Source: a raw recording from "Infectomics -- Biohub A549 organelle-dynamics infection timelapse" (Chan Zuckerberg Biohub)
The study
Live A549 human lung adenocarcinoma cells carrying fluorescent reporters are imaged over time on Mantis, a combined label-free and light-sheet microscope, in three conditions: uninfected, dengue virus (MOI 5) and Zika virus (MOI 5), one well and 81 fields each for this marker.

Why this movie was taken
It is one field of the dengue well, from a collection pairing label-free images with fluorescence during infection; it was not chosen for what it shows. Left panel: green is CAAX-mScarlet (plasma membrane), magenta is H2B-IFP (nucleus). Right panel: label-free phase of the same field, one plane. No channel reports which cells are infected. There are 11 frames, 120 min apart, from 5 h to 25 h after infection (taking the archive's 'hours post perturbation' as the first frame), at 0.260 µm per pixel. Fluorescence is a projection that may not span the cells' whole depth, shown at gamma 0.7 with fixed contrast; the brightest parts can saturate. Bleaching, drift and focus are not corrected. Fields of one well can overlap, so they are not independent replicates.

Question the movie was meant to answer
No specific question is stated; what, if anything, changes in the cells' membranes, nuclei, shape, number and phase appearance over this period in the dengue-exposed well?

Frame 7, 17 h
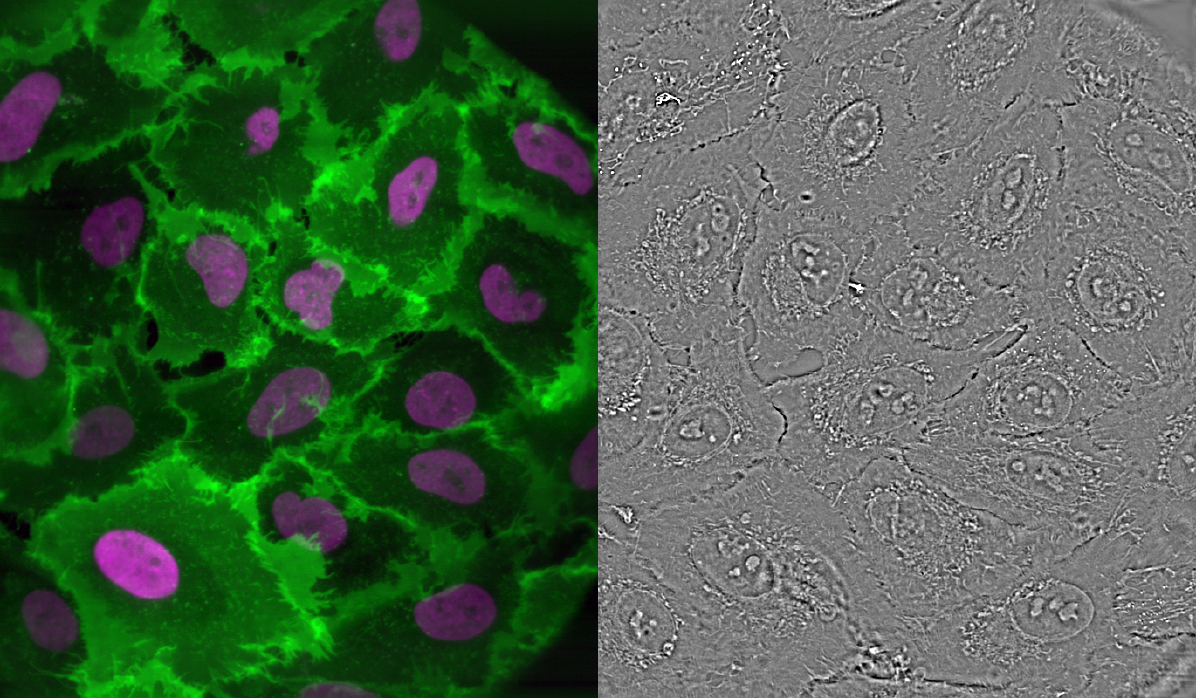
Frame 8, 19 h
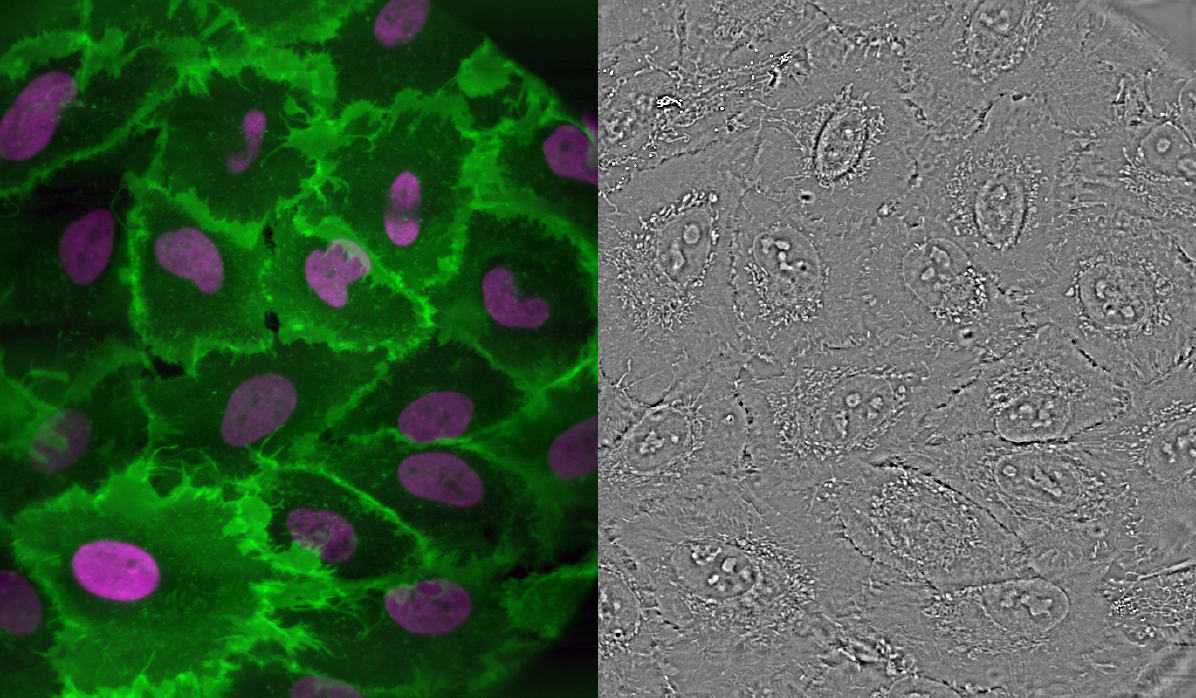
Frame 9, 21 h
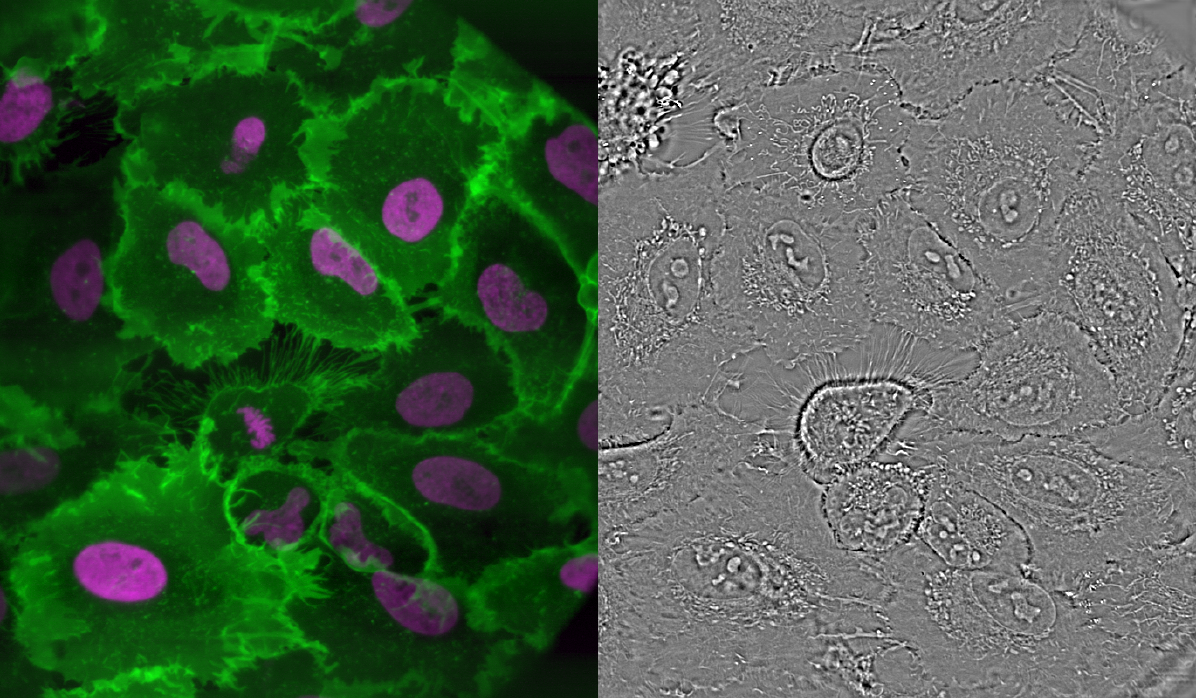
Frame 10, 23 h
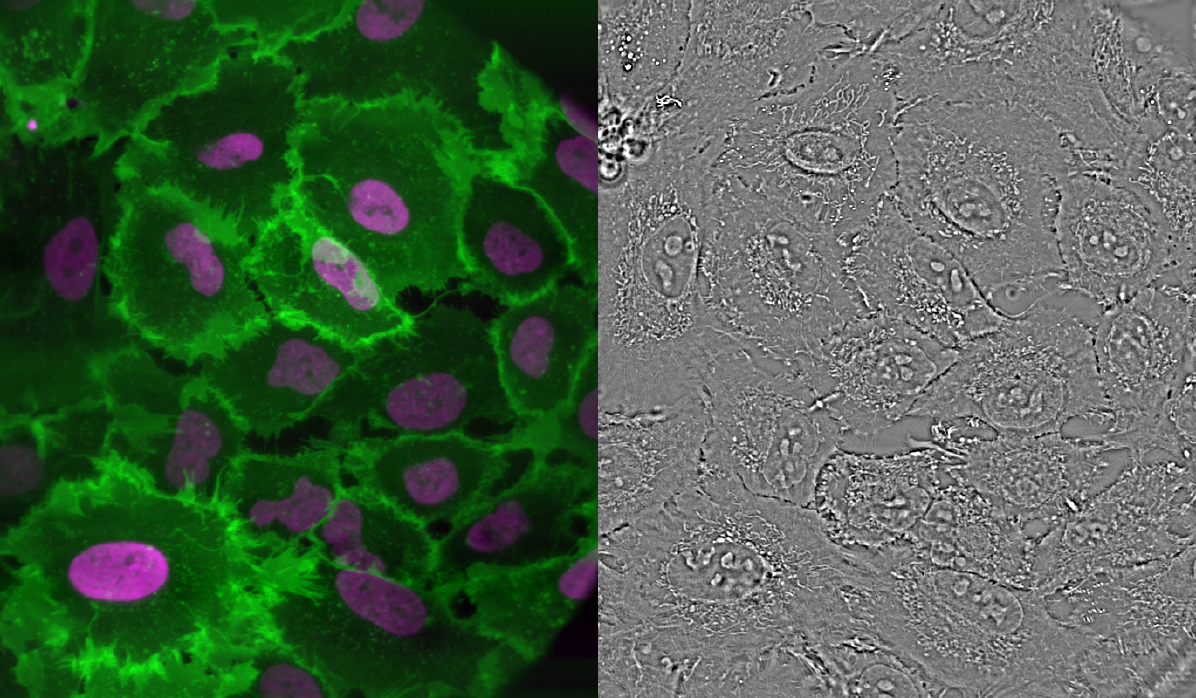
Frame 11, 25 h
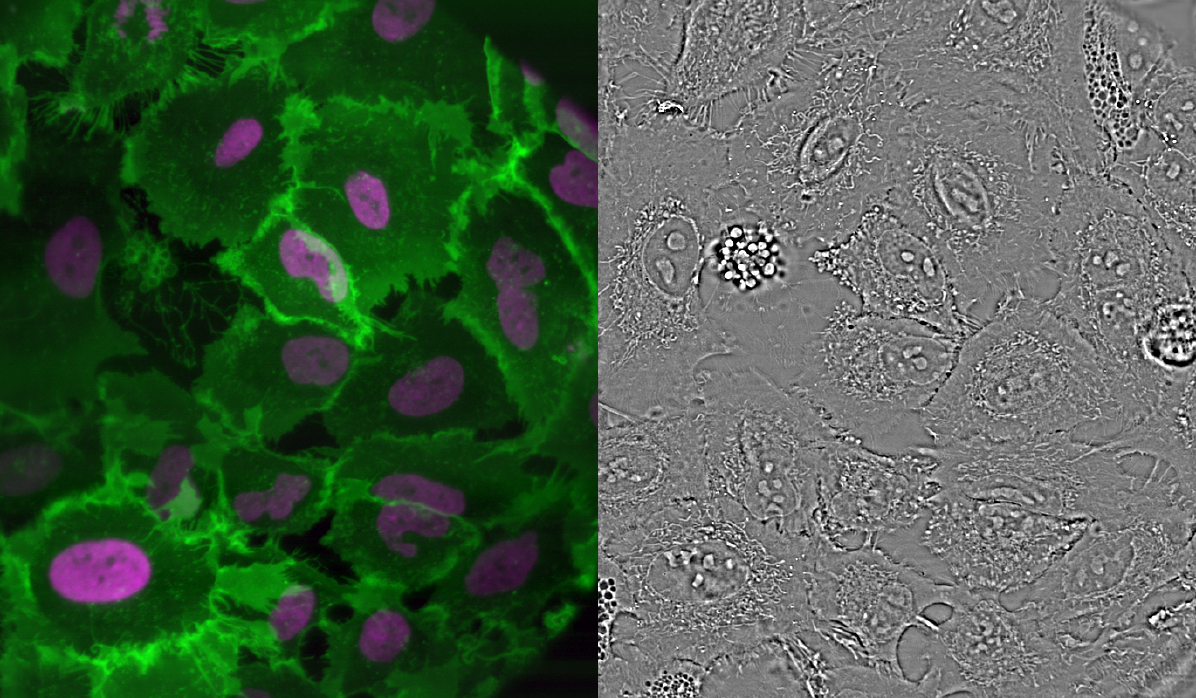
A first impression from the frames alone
Abrupt late vacuolation in two widely separated places. Frames: round, phase-dark bodies appear in one marginal cell at 23 h. By 25 h they fill it, and similar packs are present at the opposite margin, while the cells between look ordinary. Phase polarity is opposite to that of the dense nucleoli, which favours fluid-filled bodies over lipid droplets. Established: Zika can produce ER-derived vacuoles and paraptosis-like death; endosome or macropinosome swelling looks similar. Inference: nearly simultaneous onset in separate cells, with neighbours spared, would fit a cell-by-cell threshold such as a late stage of dengue infection, but infection status is unknown. The three uninfected fields compared in the summary lacked such vacuoles over the late frames, and one other dengue field had a vacuolated cell.

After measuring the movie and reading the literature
A few cells fill with vacuoles after dengue exposure
In one dengue-exposed culture, three or four packs of micrometre-sized bubbles appeared in still-spread lung cells near one day after infection, and one cell seen whole filled between two frames two hours apart; none was seen in two uninfected fields, but nothing shows which cells were infected and the numbers are too small to blame the virus.

The vacuoles are real; their link to dengue is untested. No channel marks infected cells or identifies the compartment, each condition has one well, and the counts do not separate dengue from mock.

Near the upper right margin, a cell with ordinary texture at 21 h shows a fine dark mesh at 23 h and by 25 h is packed with round, phase-dark bodies up to about 2 µm across. Two more packs lie at the lower left at 25 h and not at 23 h. Frames are registered to within a pixel and mean grey is flat. Nucleoli remain bright in the same plane, and real droplets in another field are bright. So the bodies are poorer in dry mass than cytoplasm: fluid-filled vacuoles, not lipid.

Every pack in the main movie is cut by an edge, so simultaneous onset is not shown. The best case is one whole cell in dengue field 005006, which shows no overlap with this field. It has an ordinary perinuclear network at 23 h and a complete ring of vacuoles at 25 h, while staying spread with an uncondensed nucleus. The raw body count there rises only from 22 to 30, but size and contrast jump. The membrane marker does not outline the vacuoles and its perinuclear signal falls from 96 to 78. However, the whole-frame median also falls, 73 to 69, and the rim test had no positive control. An internal compartment such as endoplasmic reticulum is favoured, not shown. Projection cannot create the phase-dark bodies, which come from a single plane; but that single plane could make onset look more abrupt, and the fluorescence projection could hide thin rims.

By field, the phenotype is in 2 of 3 dengue (two share a margin), 0 of 2 mock and 0 of 1 Zika. By cell, at most 4 against 64 dengue nuclei and 0 against 46 mock; four random events would all fall in dengue about 11% of the time. An automatic score could not replace inspection.

There is no source paper. The nearest opened work, PMC6971992, reviews time-lapse and EM evidence of ER-derived vacuoles and paraptosis-like death with Zika. Dengue raises vacuolated monocytes in blood at 24 h (PMC8121593). What remains new is the live onset in a dengue-exposed A549 cell, seen whole once. Blind scoring of all 81 fields per well, later filming, and ER marker with dengue antigen would decide it.

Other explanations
1. Stress unrelated to virus, or rare spontaneous vacuolation (as the cause): about 45%, level with infection; about 10% other. For: one well, at most four cells, counts compatible with chance, a dying cell touching the 005006 cell. Against: neither mock field opened shows it through 25 h.
2. Swollen macropinosomes or endosomes (as the compartment), about 25%. For: phase-lucent round bodies; vacuolation of A549, which carry K-Ras G12S, is reported with a non-viral agent (abstract). Against: no CAAX rims, but that test lacks a positive control and CAAX can be lost as endosomes mature; tight perinuclear ring.
3. Swollen mitochondria or lysosomes, about 25%. Not separable here.
4. Lipid droplets, under 5%. Bright droplets in 007006 show the opposite polarity.
5. Focus or reconstruction artefact, under 3%. Nucleoli and neighbours keep normal contrast in the same frame. A single phase plane could still have missed vacuoles above or below it earlier, so onset may look faster than it was.
6. Immigration of already vacuolated cells. Possible for both lower-left packs. Unlikely for the upper-right cell, where a mesh precedes the bodies, and for the 005006 cell, followed by eye by its bright nucleus from 19 to 25 h.

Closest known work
Nearest opened: PMC6971992 (passages read), a review reporting that time-lapse and EM showed extensive ER-derived vacuoles and paraptosis-like death in Zika-infected cells. Same: late large vacuoles followed live. Differs: Zika, and ER origin shown there. Its primary source, PMC5470047 (Monel 2017), is not in the open collection, so whether it tested dengue is unknown to me.
PMC8121593 (passages read): dengue raises vacuolated monocytes in whole blood at 24 h (82.5% versus 24.1%), linked to TNF-alpha. Same virus and time; different cell, fixed, no onset.
PMC7508361 (passages read): Zika in human myoblasts, caspase-independent vacuolization at 48 h by EM.
PMC6249643 (passages read): label-free holo-tomography of vaccinia, herpes and rhinovirus effects; no vacuole passage found.
PMC3966871 (word search only): dengue-2 A549 proteome; no vacuolation passage found.
PMC9267113 (abstract only): a drug vacuolates A549; non-viral rival.
Left as new: at most, the live onset in a dengue-exposed A549 cell, with n = 1 whole cell.

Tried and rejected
Frame jump, drift and display change: rejected. Lipid droplets: rejected on polarity. Automatic dark-blob count as a condition test: failed, since the first version missed the packs and the second scored dying clumps nearly as high; absence elsewhere rests on unblinded inspection. Simultaneous onset in the main field: not established. Dengue versus mock at cell level: not distinguishable (about 11% by chance). Dengue versus Zika: one Zika field, no claim. CAAX rim and perinuclear CAAX drop: kept as weak, lacking a positive control and a neighbour control.

